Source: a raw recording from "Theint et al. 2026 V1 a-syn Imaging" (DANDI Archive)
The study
Lewy body dementias involve alpha-synuclein aggregates in cortical neurons and impaired visual perception. The authors inject primary visual cortex (V1) of Thy1-jRGECO1a mice with alpha-synuclein pre-formed fibrils, which seed aggregates, or a control solution, then image awake mice through a cranial window over the following months.

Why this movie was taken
It is one of many recordings of spontaneous or visually evoked activity, not chosen for what it shows. Mouse 909, awake and head-fixed, upper layers of V1, 4 months after injection; fibrils or control is not stated. Two-photon imaging of jRGECO1a, a red calcium indicator that brightens when neurons fire; aggregates are not reported. Left: fluorescence. Right: the same field as dF/F against each pixel's 30th percentile, black 0% to white +85%; faint flickering grain is photon noise. By protocol, gratings in one of 8 directions appear to the opposite eye for 1 s, then 3 s of gray screen; onsets and directions are not in the file. Excerpt of 600 of 1500 raw frames (10 Hz), 4 averaged per frame (0.4 s), 0-59.6 s; brief events are blurred. Frames aligned and smoothed; motion in depth and bleaching uncorrected. Pixels 1.1 µm; view may be rotated or mirrored.

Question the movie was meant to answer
Which cells change their calcium signal while gratings are shown, when, and how strongly?

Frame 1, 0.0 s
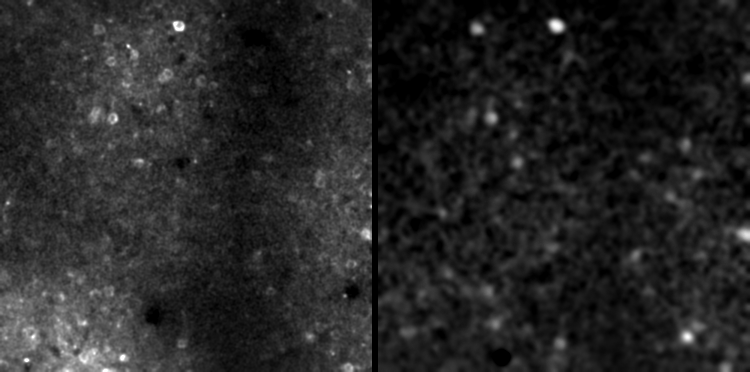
The upper-layer V1 neurons are in a sparse activity state: most sit near their own baseline while a scattered handful carry raised calcium. Thy1 drives jRGECO1a mainly in pyramidal cells. Several somata appear as rings because the sensor carries a nuclear export signal (PMC6181368), so it fills the cytoplasm and is largely kept out of the nucleus, and the haze between them is neuropil, the mesh of dendrites and axons. The small dark holes are probably vessels cut across, and the broad dim band is probably the shadow of a larger vessel nearer the surface.

When a pyramidal cell spikes, voltage-gated channels admit calcium, which jRGECO1a reports within tens of milliseconds. In Thy1-jRGECO1a mice the signal then halves in only about 0.11-0.18 s (V1 under anesthesia, PMC6181368), so each 0.4 s frame blends recent spikes and a burst can be largely gone one frame later. In mouse V1 many such cells prefer particular grating directions, and neighbours often differ in preference. The gratings therefore test which cells are recruited and how reliably, in cortex that may or may not have been seeded with fibrils.

Now one ring-shaped soma is strongly above baseline, as are cells at the opposite edge, while in the close-up a soma is moderately raised beside weaker neighbours. With no onset times, I cannot tell whether this is a visual response, spontaneous firing or the tail of earlier spikes.

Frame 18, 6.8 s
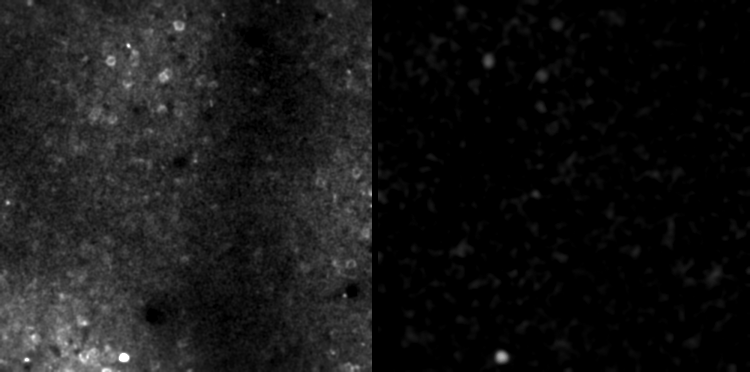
Activity passes among small, changing sets of pyramidal cells, while one cell at the field corner fires twice, 4 s apart. The cell that was strongest at the start is near baseline by 1.2 s, as expected when spiking stops and calcium is pumped out and buffered. The corner soma, silent until then, is raised from 1.2 to 2.0 s and again, to the top of the scale, from 5.2 to 6.0 s. That interval equals the grating cycle, so it may be following the stimulus, though two episodes cannot prove it.

Different somata are modestly raised at 2.4 s and a loose cluster at 3.2 s. At 5.6 s a few widely separated cells are strongly raised while the neuropil brightens across the field; by 6.0 s most of this has fallen back, and by 6.8 s only weakly raised somata remain. The neuropil rise probably reflects shared input to many dendrites and axons, from a grating or an arousal change.

One compact, filled body without a dark nucleus brightens from 1.6 to about 3.2 s, fades, and brightens again from 5.6 s, just after each rise of the corner cell. It could be a soma with its own calcium rhythm or a bright object moving through focus, so I would not yet count it as a response.

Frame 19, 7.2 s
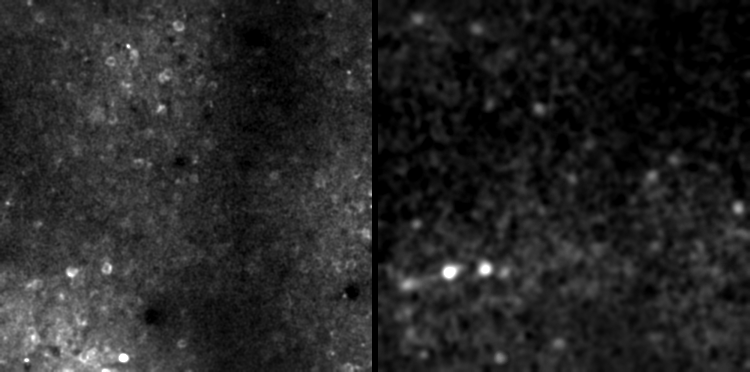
A new small group of pyramidal cells fires, and the neuropil around it becomes active again. Two neighbouring somata, both quiet at 6.8 s, reach the top of the dF/F scale within one 0.4 s frame, which suggests each fired a burst rather than one spike. Both now stand out as rings in the raw fluorescence, so these are cytoplasmic calcium rises in real cells. Weaker somata flank the pair, and a faint streak beside one bright cell is probably a dendrite lying in the plane. Shared input could explain the joint rise, but one event does not show that they share a preferred direction.

The neuropil brightens mainly in the part of the field around and beside this group. Gratings start 4 s apart, so this rise and the one at 5.6 s cannot both be onset responses; one may be an offset response or spontaneous. Meanwhile a soma active at 6.8 s returns to near baseline, and the compact filled body weakens.

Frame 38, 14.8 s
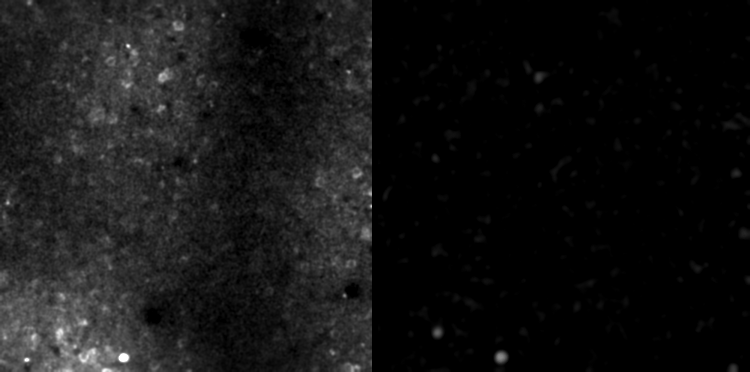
The network keeps handing activity between small sets of pyramidal cells, then falls into its quietest state so far. The pair from 7.2 s separates: by 8.4 s one soma is still raised while its partner is near baseline, so they probably differ in spiking or decay, and other widely scattered somata are strongly raised. The neuropil stays high to 9.6 s with fewer bright somata. At 12.4 s another spread-out group rises, including a soma with a curved process, probably a dendrite carrying calcium from its spikes.

The corner soma fires again from 9.2 to 10.0 s and from 13.2 to 14.0 s, each time as the scattered somata fade. With 1.2 and 5.2 s, that makes four onsets exactly 4 s apart, so it very probably follows the grating cycle. The two stronger group episodes, at 8.4 and 12.4 s, are also 4 s apart.

Fine structure is less sharp between about 8.4 and 11.2 s, so a movement probably blurs that stretch. By 13.6 s most of the 12.4 s group has decayed, and by 14.8 s nearly all the neuropil is at or below baseline. The static pattern of rings is normal there, so this trough probably reflects reduced shared input more than defocus. The compact body, low at 12.4 s, stays raised into the trough, unlike its neighbours.

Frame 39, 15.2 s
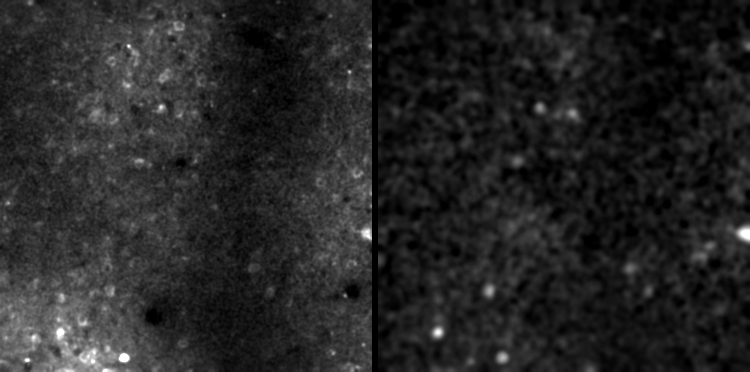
The cortex leaves its quiet state within one 0.4 s frame, as a small set of pyramidal cells fires and the neuropil recovers. A cell cut by the field edge, near baseline at 14.8 s, reaches the top of the dF/F scale and brightens in raw fluorescence, probably from a burst of spikes. It was also raised around 0, 4.8, 8.0 and 12.4 s, so it is one of the more regularly recruited cells. Two nearby somata and a separate, previously silent cell rise moderately, and a soma already raised climbs further. Another, weakly active before, falls to baseline, so cells are exchanged rather than all brightening together.

The neuropil returns to above baseline almost everywhere, probably through renewed shared input. The compact filled body does not move oppositely here: it stays raised, slightly more than at 14.8 s. The quiet rings and vessel holes also keep their appearance, so a depth shift is not needed to explain this rise.

The rise comes 2.8 s after the 12.4 s group was seen; without either cell group's exact onset, it neither confirms nor excludes the 4 s grating cycle.

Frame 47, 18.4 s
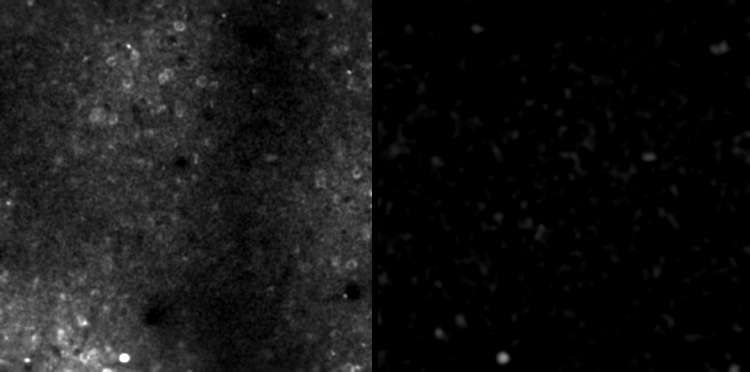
The cortex goes through its broadest recruitment so far and then falls quiet again. At 15.6 s the edge cell is still high while a few other somata join modestly. By 16.4 s scattered pyramidal cells and the neuropil rise together, two somata near the top of the dF/F scale. At 16.8 s a partly different set dominates, including a loose cluster, while the strongest cells have largely faded, so recruitment is staggered.

By 17.2 s most of this has collapsed, yet the corner cell becomes bright and stays raised through 18.0 s. This is its fifth onset at exact 4 s spacing (1.2, 5.2, 9.2, 13.2, 17.2 s), so it is not firing independently: it probably responds late in the grating cycle, as a delayed or offset response. At 18.4 s nearly all the neuropil is below baseline, almost as low as at 14.8 s, probably reflecting withdrawn shared input.

Strong episodes at 8.4, 12.4 and 16.4 s now fit the 4 s grating cycle better, though onsets remain unknown. The compact filled body is again dark at the peak and raised from 17.6 s. Small bright spots and vessel holes do not change with it, so it is more likely a cell active when the others are quiet than a gauge of brain movement.

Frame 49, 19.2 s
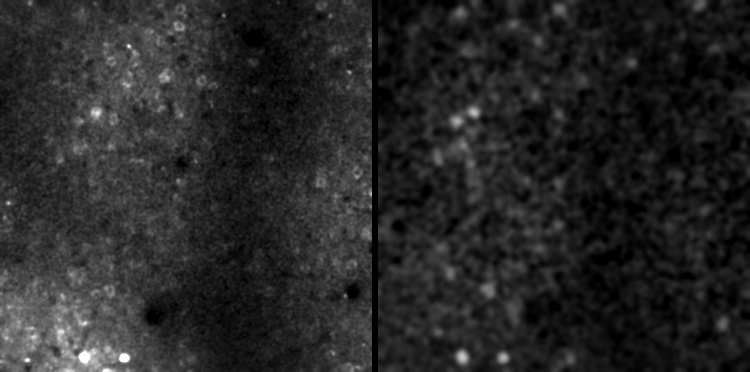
The cortex passes through the floor of its quiet phase and is re-engaged within one frame. At 18.8 s the neuropil sinks to the lowest level so far, while the compact filled body brightens; by 19.2 s the neuropil is above baseline almost everywhere. The quiet ring-shaped somata, small bright spots and vessel holes look the same on both sides of this step, so the plane has not visibly moved, and a loss and return of shared input is the likelier cause. Clearance is fast enough for such steps, since this sensor's signal halves in about 0.11-0.18 s in Thy1 mice (PMC6181368).

Two neighbouring somata rise well above the recovered neuropil, one becoming clearly brighter in raw fluorescence, probably from spiking. A second very bright body appears beside the first within the same frame, in a place already moderately bright before; a strong burst is the likelier reading.

The troughs at 14.8 and 18.8 s and rebounds at 15.2 and 19.2 s repeat 4 s apart. That fits the grating cycle, although a stimulus-linked change of arousal could contribute.

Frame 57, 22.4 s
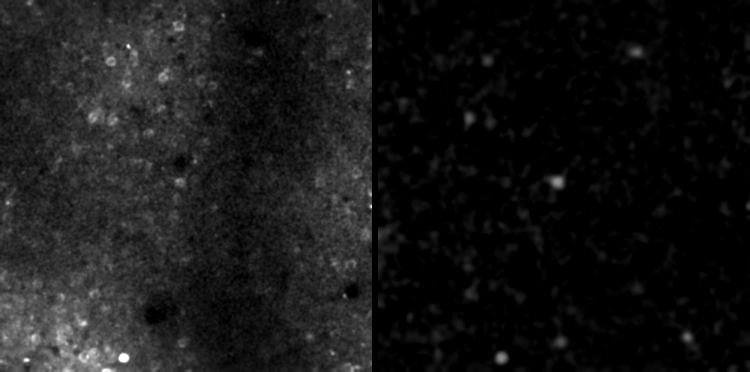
The pyramidal cells go through another broad, brief recruitment, then the tissue enters a deepening trough. The neighbouring pair from 19.2 s weakens by 19.6 s and is gone by 20.4 s, a decay that supports real spiking. The second filled body also fades gradually, about halfway down by 19.6 s and back to its earlier level by about 21.2 s, which fits a calcium transient better than an object crossing the focus.

At 20.4 s the edge cell fires almost alone. By 20.8 s one ring-shaped soma becomes very bright in raw fluorescence, probably from a burst, as scattered cells and the neuropil rise. Most of this fades by 21.2 s, exactly when the corner soma fires again; it stays raised to 22.0 s, keeping its 4 s spacing without a miss. The group peak comes 4.4 s after 16.4 s, roughly fitting the grating cycle at this sampling.

By 22.4 s the neuropil is below baseline while the compact filled body is raised. The pattern of rings and vessels is unchanged, so reduced shared input remains the better explanation. A soma beside a vessel climbs from 22.0 to 22.4 s, probably from spiking of its own.

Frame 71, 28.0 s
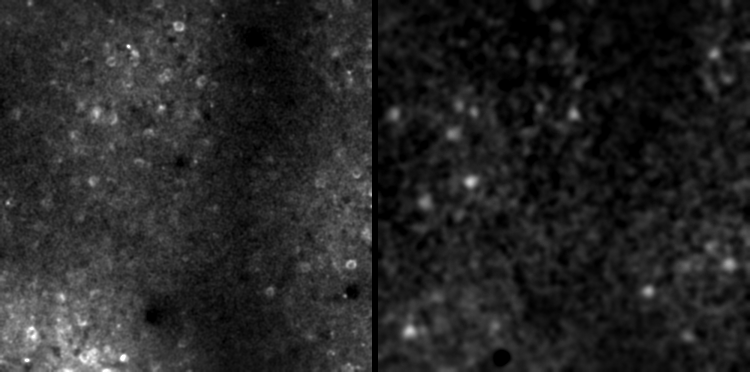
The pyramidal cells pass through a deep trough, a modest recruitment, a second trough and then a stronger recruitment carried by successive groups. The neuropil reaches its lowest level so far at 22.8 s, and the vessel-side soma from 22.4 s is back at baseline in that frame. At 24.4 s an edge cell is strongly raised; at 24.8 s it gives way to another edge cell and several scattered somata as the neuropil peaks. By 25.2 s activity is sparser, but the corner cell becomes bright and stays raised to 26.0 s, 4 s after its last firing.

At 27.2 s two somata reach the top of the scale, probably from bursts. By 28.0 s both have largely decayed, while about ten others, scattered widely, are moderately raised, several brightening as rings in raw fluorescence. Direction preference or different onset times could explain the handover.

The compact filled body is raised in the 22.8 and 26.0 s lulls and dark at 24.8 and 28.0 s, so it keeps alternating with the other cells. Episodes at 20.8, 24.8 and 28.0 s are compatible with gratings every 4 s, with unequal strength as expected if each direction drives different cells.

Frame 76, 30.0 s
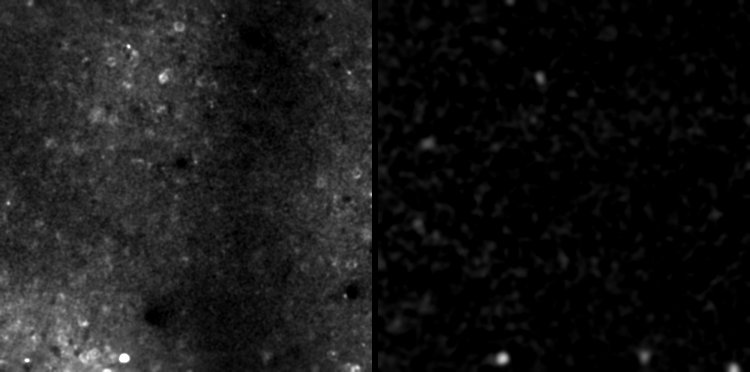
The pyramidal cells finish their staggered recruitment, and the tissue drops into another trough as the corner cell takes over. Most of the 28.0 s group fades by 28.4 s, when a different soma fires. At 28.8 s a ring-shaped soma, quiet before, becomes one of the brightest in raw fluorescence, probably from a burst.

By 29.2 s this soma and nearly all the neuropil have fallen together within one frame. With a half-decay of about 0.11-0.18 s in Thy1-jRGECO1a mice (PMC6181368), clearance can account for that if firing stops everywhere at once. The ring pattern does not change at that step, so a depth shift is not needed. The compact filled body goes from dark to well raised by 29.6 s. At 30.0 s one ring-shaped soma brightens weakly against the dark neuropil.

The corner cell is raised from 29.2 to 30.0 s. It is the same ring-shaped soma that fired at 17.2, 21.2 and 25.2 s and before, and its onsets are 4 s apart to within a frame. Independent firing is therefore very unlikely; a late or offset response tied to the grating cycle explains it best.

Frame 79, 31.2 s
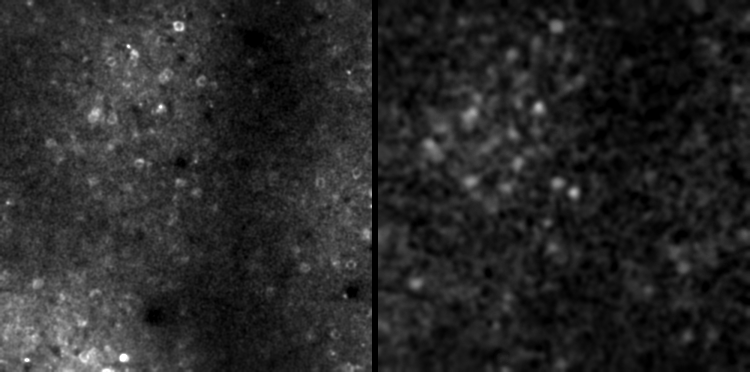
The pyramidal cells leave the trough in a staggered recruitment that builds into a loose local cluster. The neuropil is darkest at 30.4 s, yet one soma is already faintly raised; it peaks at 30.8 s, bright in raw fluorescence, and is weaker by 31.2 s. This rise before the neuropil recovers favours real spiking, probably a burst. Other somata rise moderately at 30.8 s, and by 31.2 s about ten in one part of the field are raised together. Two close neighbours differ in timing: one is up at 30.8 s, the other only at 31.2 s.

The neuropil rises on the side of the field holding this cluster more than on the other, suggesting shared local input. The compact filled body falls back toward baseline as the others rise, continuing its opposite timing, while the fixed pattern of rings and vessels stays the same. The soma raised at 30.0 s fades instead.

Rebounds at 27.2 and 31.2 s continue the 4 s spacing, which favours drive locked to the grating cycle.

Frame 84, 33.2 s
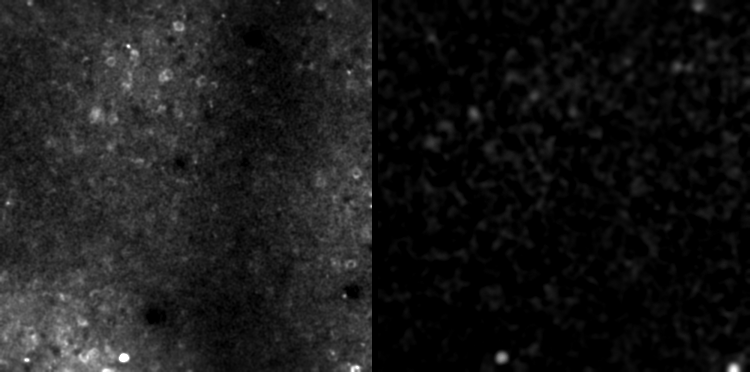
The pyramidal cells finish this recruitment as a relay, and the tissue then sinks into the next trough. One soma in the active cluster, moderately raised at 31.2 s, reaches the top of the scale at 31.6 s, then fades gradually through 32.8 s. This course over several frames is longer than the sensor's own decay, so the cell probably keeps firing after its peak. A cell in the brighter tissue near the compact filled body is raised only at 31.6 and 32.0 s, and others peak at 32.4 s, when the neuropil has already dimmed. Some cells therefore outlast or follow the population rise, perhaps through different response timing.

By 33.2 s nearly all somata and neuropil are low. The compact body, dark at 31.6-32.0 s, is raised again from 32.4 s, once more taking its turn as the others fall silent.

The corner cell brightens at 33.2 s, 4 s after its last onset, again just as the rest decline. Its timing fits a delayed or offset response locked to the grating cycle.

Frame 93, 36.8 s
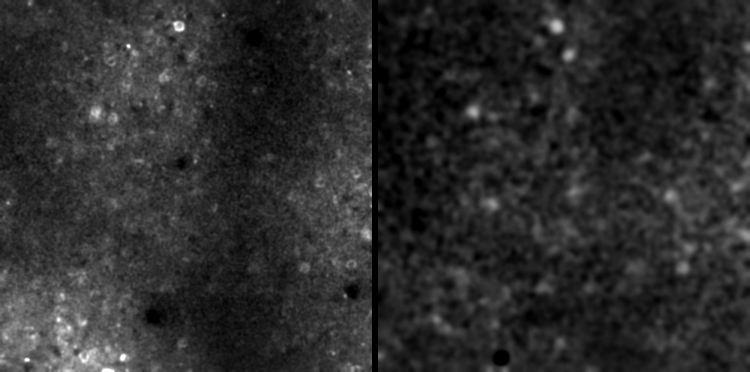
The pyramidal cells pass through the deepest trough so far and re-enter a recruitment that builds in steps over more than a second. The neuropil is darkest at 34.8 s, about 12% below its usual floor and with almost no soma active, recovers first on one side of the field at 35.2 s, and rises broadly by 36.0 s. At 36.4 s it collapses for a single frame, then rebounds to its highest level of this episode at 36.8 s. Rings and vessel holes stay sharp through this dip, so it is probably a brief lull in shared input.

One ring-shaped soma reaches the top of the scale at 36.0 s and remains raised through the lull to 36.8 s; repeated spiking is the likeliest cause. Another soma is raised from 35.2 s, peaks at 36.0 s and is gone by 36.4 s, and others become moderately active at 36.8 s, continuing the staggered pattern.

The corner cell fades by 34.4 s and stays low at 35.2 s although the compact filled body is raised then, so the two are not following one change of focus. The compact body goes dark from 36.0 to 36.8 s, including the 36.4 s lull. The recovery again comes about 4 s after the last.

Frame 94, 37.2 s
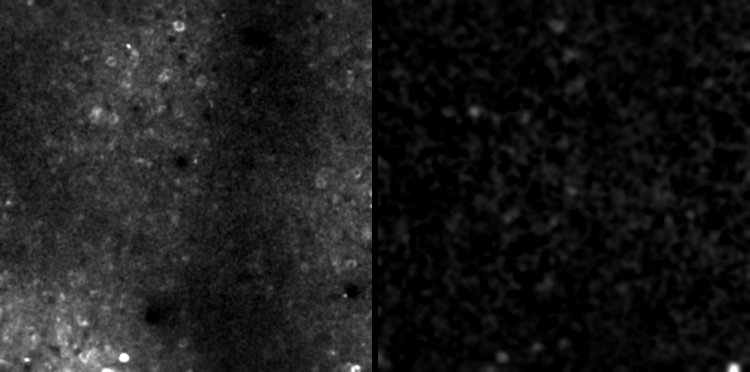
The pyramidal cells' recruitment ends abruptly as firing stops almost everywhere and the corner cell starts. Within one frame nearly all the neuropil falls close to baseline. That is fast, but this sensor's signal halves in about 0.11-0.18 s in Thy1 mice (PMC6181368), so clearance can produce it once input is withdrawn. The pattern of quiet rings and vessel holes changes no more than between any two frames, so a change of plane is not needed. The compact filled body goes from dark to modestly above baseline at the same moment.

The soma that peaked at 36.0 s is now only weakly raised but still a clear ring, as expected of falling calcium. Another soma keeps a small part of its signal, perhaps through slower decay or a few later spikes.

The corner cell jumps to the top of the scale as the others collapse, 4 s after 33.2 s. This unbroken late timing rules out coincidence and suits an offset or delayed visual response.

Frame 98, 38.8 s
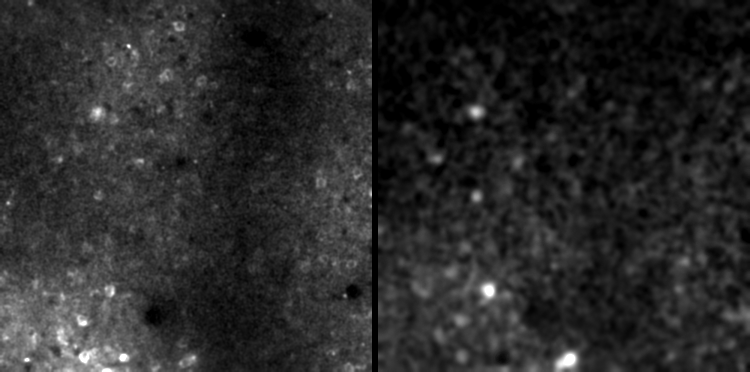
The pyramidal cells come out of the lull as another relay. Activity is lowest at 37.6 s; one soma then peaks at 38.0 s and is gone by 38.4 s, when several scattered somata rise while the compact filled body is still slightly above baseline. That body is back near baseline only at 38.8 s, so it trails the first rises rather than causing them.

By 38.8 s one early soma has dimmed, while its neighbour and an edge cell reach the top of the scale, probably from bursts. A faint curved process near that neighbour may be a dendrite. The neuropil recovers most in the half of the field around this group, by about 15% against 6% elsewhere, suggesting shared input that favours this part of the cortex.

The corner cell fades over about 0.8 s while the compact body climbs to its 38.0 s peak. Several frames of fading exceed the sensor's own decay, so its firing probably tapers rather than stopping at once. The recovery is again roughly 4 s after the last.

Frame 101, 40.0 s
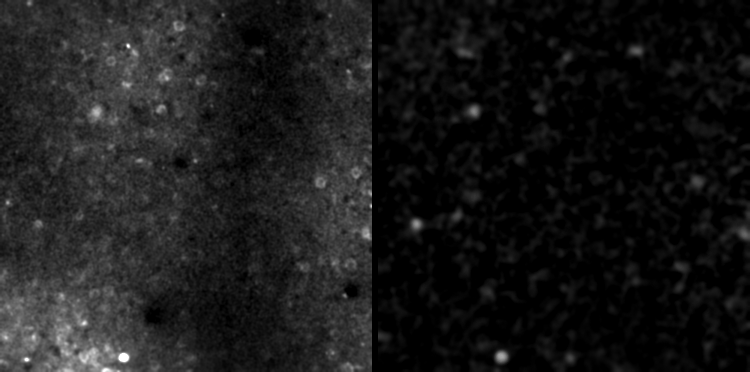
The pyramidal cells finish this relay while shared input probably withdraws. The neuropil drops sharply by 39.6 s while the compact filled body is still dark; that body climbs well above baseline only at 40.0 s, when the neuropil is darkest. The loss of population firing therefore comes first, and the compact body's rise follows it.

Cells also differ in persistence. The soma that was strongest within the local cluster at 38.8 s is weak by 39.2 s, while the edge cell stays bright one frame longer. Another soma, moderate at 38.8 s, holds the top of the scale through 39.2 and 39.6 s, then decays, suggesting continued spiking rather than one brief burst.

One soma lights up only at 39.6 s and keeps most of its signal at 40.0 s as the neuropil empties around it, so it fires late in the episode.

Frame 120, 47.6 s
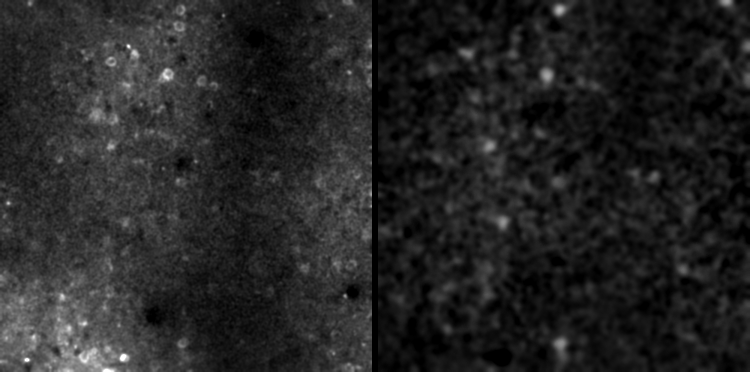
The pyramidal cells fire briefly, fall into the longest silence so far, then go through two more recruitments that share some members. At 40.4 s two somata are strongly raised and at 40.8 s a ring-shaped soma takes over. From 41.6 to 42.8 s the whole field is near silent. A cell at the field edge fires first at 43.6 s, and by 44.0 s the neuropil is raised, one soma is at the top of the scale and several are moderate. Renewed shared input explains this best, as the fixed structure of the tissue does not change.

The strongest soma of 44.0 s fires again at 46.8 s and is modestly raised at 47.6 s. A nearby ring-shaped soma, moderate at 44.0 s, reaches the top of the scale at 47.2 s, suggesting repeated but variable drive.

At 46.4 s one cell fires nearly alone, probably a burst: its ring was already in focus at 45.2 s and remains visible at 47.6 s after the signal decays.

The corner cell returns at 41.2 s, weakly, and from 45.2 to 46.0 s, again 4 s apart. It is gone at 46.4 s while the compact filled body is raised, so the two do not share one change of focus; a late or offset response fits better.

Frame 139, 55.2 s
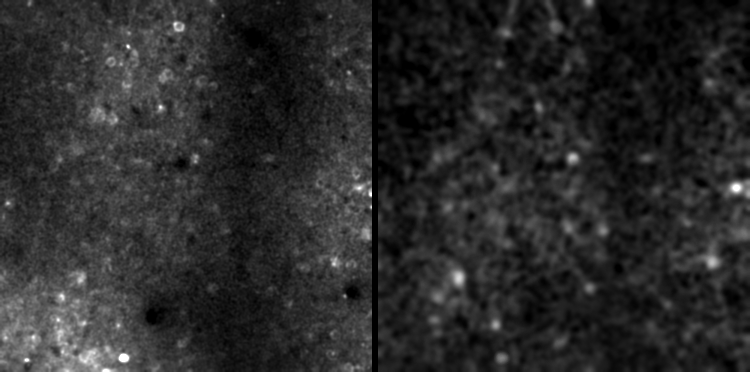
The pyramidal cells finish one recruitment, pass through two quiet periods between which individual cells fire strongly, and then return to a broad recruitment. From 48.0 to 48.8 s an edge cell holds the top of the scale while the neuropil dims around it, so it keeps firing after shared input wanes; a second edge cell and a ring-shaped soma are strong only at 48.0-48.4 s. The neuropil is darkest at 50.4 s and almost silent at 51.2 s, yet single somata fire, one strong at 51.2 s and gone by 52.8 s.

The corner cell fires weakly from 49.2 to 50.0 s. At 52.4-52.8 s an adjacent soma, not the corner cell itself, reaches the top of the scale as neuropil rises in that part of the field; the corner cell is clearly seen beside it only at 53.2-53.6 s, roughly on its 4 s schedule. It is nearly silent by 54.0 s when the compact filled body is raised.

By 55.2 s widely spread somata and neuropil rise together. Thin processes leading from two somata are probably dendrites carrying calcium. The compact body is still modestly raised, so this recovery is best read as shared input; its 4 s timing points to the gratings.

